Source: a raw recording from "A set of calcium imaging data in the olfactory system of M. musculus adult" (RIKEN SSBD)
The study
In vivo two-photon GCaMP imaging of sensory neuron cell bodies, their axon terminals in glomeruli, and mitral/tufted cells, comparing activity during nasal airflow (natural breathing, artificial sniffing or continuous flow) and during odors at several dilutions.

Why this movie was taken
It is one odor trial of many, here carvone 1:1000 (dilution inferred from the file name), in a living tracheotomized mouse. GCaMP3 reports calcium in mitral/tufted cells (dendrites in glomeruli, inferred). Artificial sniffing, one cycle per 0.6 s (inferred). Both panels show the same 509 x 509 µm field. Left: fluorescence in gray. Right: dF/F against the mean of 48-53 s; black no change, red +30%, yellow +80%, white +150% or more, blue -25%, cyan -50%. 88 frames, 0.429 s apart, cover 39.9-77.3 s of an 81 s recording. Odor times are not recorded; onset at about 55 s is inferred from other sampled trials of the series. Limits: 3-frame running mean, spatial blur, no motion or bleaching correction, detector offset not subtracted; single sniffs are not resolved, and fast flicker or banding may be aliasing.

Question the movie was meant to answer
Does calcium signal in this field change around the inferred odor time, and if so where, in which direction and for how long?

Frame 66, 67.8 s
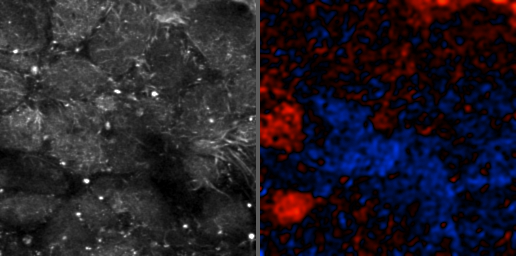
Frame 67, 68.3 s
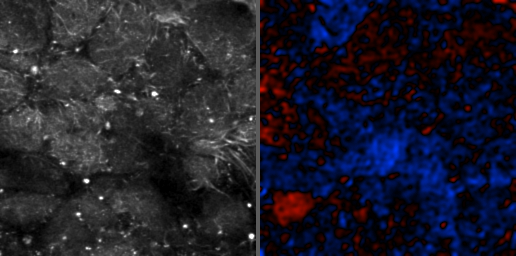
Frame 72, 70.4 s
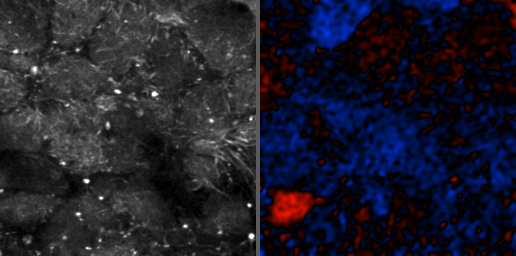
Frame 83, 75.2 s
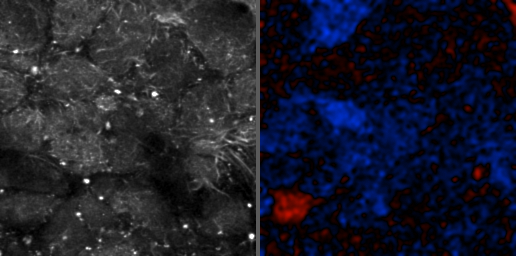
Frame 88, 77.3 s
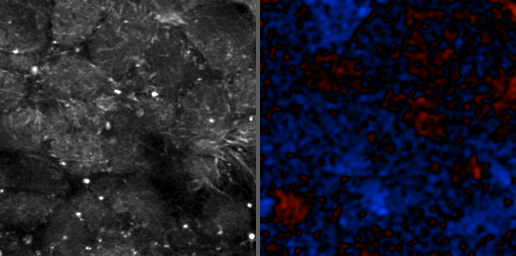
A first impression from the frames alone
Calcium turns up after the other responders collapse, then stays raised for about 9 s. Seen: signal falls with the others to about 12% at 68.3 s, turns up to about 18% at 68.7 s, holds near 15-20% and eases to about 6% at 77.3 s. The strongest glomerulus lost its response in about 1.3 s. Passive clearance cannot produce an upturn. The notes report similar upturns in two sister recordings, so chance flicker is less likely. Inference: a sensitive receptor still detecting residual carvone, release from inhibition at odor end, or persistent mitral/tufted firing. A caution: this body was also somewhat above the reference at 39.9 and 44.6 s, so part of the excess could reflect a low reference period.

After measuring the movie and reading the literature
One glomerulus stays active after the odor response ends
In three of three repeat recordings of one field, one small glomerulus stayed about 11-15% above its resting calcium level for at least nine seconds after its neighbours had switched off, but the apparent "upturn" is largely a slow sampling ripple of the sniff rhythm and is not established as a separate event.

Two limits come first. The cause of this tail cannot be tested here: there is no blank, other dilution, odor sensor, sniff trace or sensory-terminal recording. And the upturn that headlined the finding did not survive as a separate event.

What does survive is simple. When carvone ends, nearly all responders in this field shut down within about two seconds. One small lower-left glomerulus does not. In three of three trials, all 20 late frames lie above every earlier pre-odor frame in its core, with averages of 11.1, 13.1 and 14.9% over the last 16 frames. Of 16 responder segments, which are not all separate glomeruli, only this one stays raised in every trial, and 14 stay below reference. Adjacent tissue is flat or down, the gray panel agrees, and movement is about half a pixel or less. This is one field, so nothing wider is claimed.

The upturn is mostly a sampling effect. A 0.6 s sniff imaged every 0.429 s should appear as a false wave at 0.664 Hz, and that wave runs through the trace, giving rises of 7-11% while odor is on. Carried forward, it predicts the later wiggles with r = 0.76-0.79. Adding a rebound improves the fit, but simulated data without any rebound matched that improvement in 2, 7 and 5 of 40 runs. The three-frame averaging and slow scan can make such an upturn; they cannot make a nine-second excess.

The wave is also a clue. After odor it is 2.4-2.5% in this glomerulus, against at most 1.3% in any equal-length window before odor, and its phase has shifted about 45 degrees to match the odor period in three of three trials. In the strongest glomerulus it almost vanishes. This suggests continuing excitation with each sniff and odor-like timing, most simply leftover carvone acting on a sensitive receptor. 

One result speaks against that: the ripple does not shrink while the tail loses roughly 30-40% of its size. Clearing odor should lower both. A lasting circuit change therefore remains a serious rival, and a supralinear indicator could explain part of the larger ripple. I put residual odor at about even odds. The sniff rhythm itself is inferred.

The nearest paper opened, PMC13066794, already describes mouse glomerular activity lasting many seconds after odor, mainly as inversion. What is left as new is a single responder that stays raised, with ripple evidence that it is still driven. The record has no paper, and the likely source, Iwata and colleagues 2017, could not be read. A new example of a known kind.

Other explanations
1. Lasting circuit change (raised gain, release from inhibition, persistent dendritic firing) that makes plain airflow more effective: fits the ripple staying constant while the mean falls; pure scaling does not fit the 45-degree phase shift, though a circuit change could also alter timing. About 30%.

2. Passive slow calcium or indicator clearance: larger responders reach zero in about 1-2 s. A supralinear indicator could enlarge ripple on a passive pedestal, so ripple size alone does not exclude this; the constant ripple and shifted phase speak against it. About 12% as sole cause.

3. OFF response or rebound as the main event: not established (2, 7, 5 of 40 null runs match it). About 7%.

4. Low reference, motion, bleaching, gain: all pre-odor frames agree, adjacent tissue flat or down, shift within a trial about 0.5 px or less, 3 of 3 trials. Focus change was not measured separately. Under 3% for the excess.

5. Separate claim: sniff aliasing accounts for most of the upturn, about 85%. 

(1-4 overlap with the main explanation in part; they concern the tail.)

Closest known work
Nearest: PMC13066794 (opened at passages). Mouse glomerular mitral/tufted dendrite imaging; odor identity decodable through a 50 s interval, OFF patterns anticorrelated with ON. Same: post-odor glomerular state over many seconds; here too most responders (14 of 16 segments) undershoot. Different, and all that is left as new: one ON glomerulus stays raised, with an enlarged, phase-shifted ripple at the expected sniff alias.

PMC3578271 (opened): juxtaglomerular cells with transient offset responses; cellular and transient, not a retained ON response.

PMC3610170 (opened): apparent offset responses can come from sniff bursts in awake mice; same caution, but sniffing here is artificial and regular (inferred).

PMC3626767 (opened): sensory-terminal recovery slower for retronasal odor; shows delivery can set recovery, not this case.

PMC7378796 (opened): sniff-locking visible in calcium imaging.

PMC9352350 (opened), PMC4585128 and PMC5719977: nothing relevant at the words searched.

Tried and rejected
Low reference: 20 of 20 late frames exceed every pre-odor frame in each file. Motion: within-trial shift about 0.5 px or less. Field-wide change: neighbouring tissue flat or down. Rebound as a separate event: not distinguishable from null simulations. Ripple as noise: exceeds all other tested frequencies after odor (2.3-2.5 against maxima 1.3-1.7); a neighbouring suppressed glomerulus shows the same ripple before and after odor, a positive control. 

Processing: the 3-frame mean cuts a 0.6 s rhythm to 19% and the slow frame rate turns it into a 1.5 s wave; together these can produce the upturn. They cannot produce a 9 s offset. Blur and region selection could change its size, not its sign, and detector offset makes percentages approximate. 

Against my reading: ripple does not fade with the tail; early onset is shared; a tail rising with file number (11, 13, 15%) has n = 3 and unknown trial order.

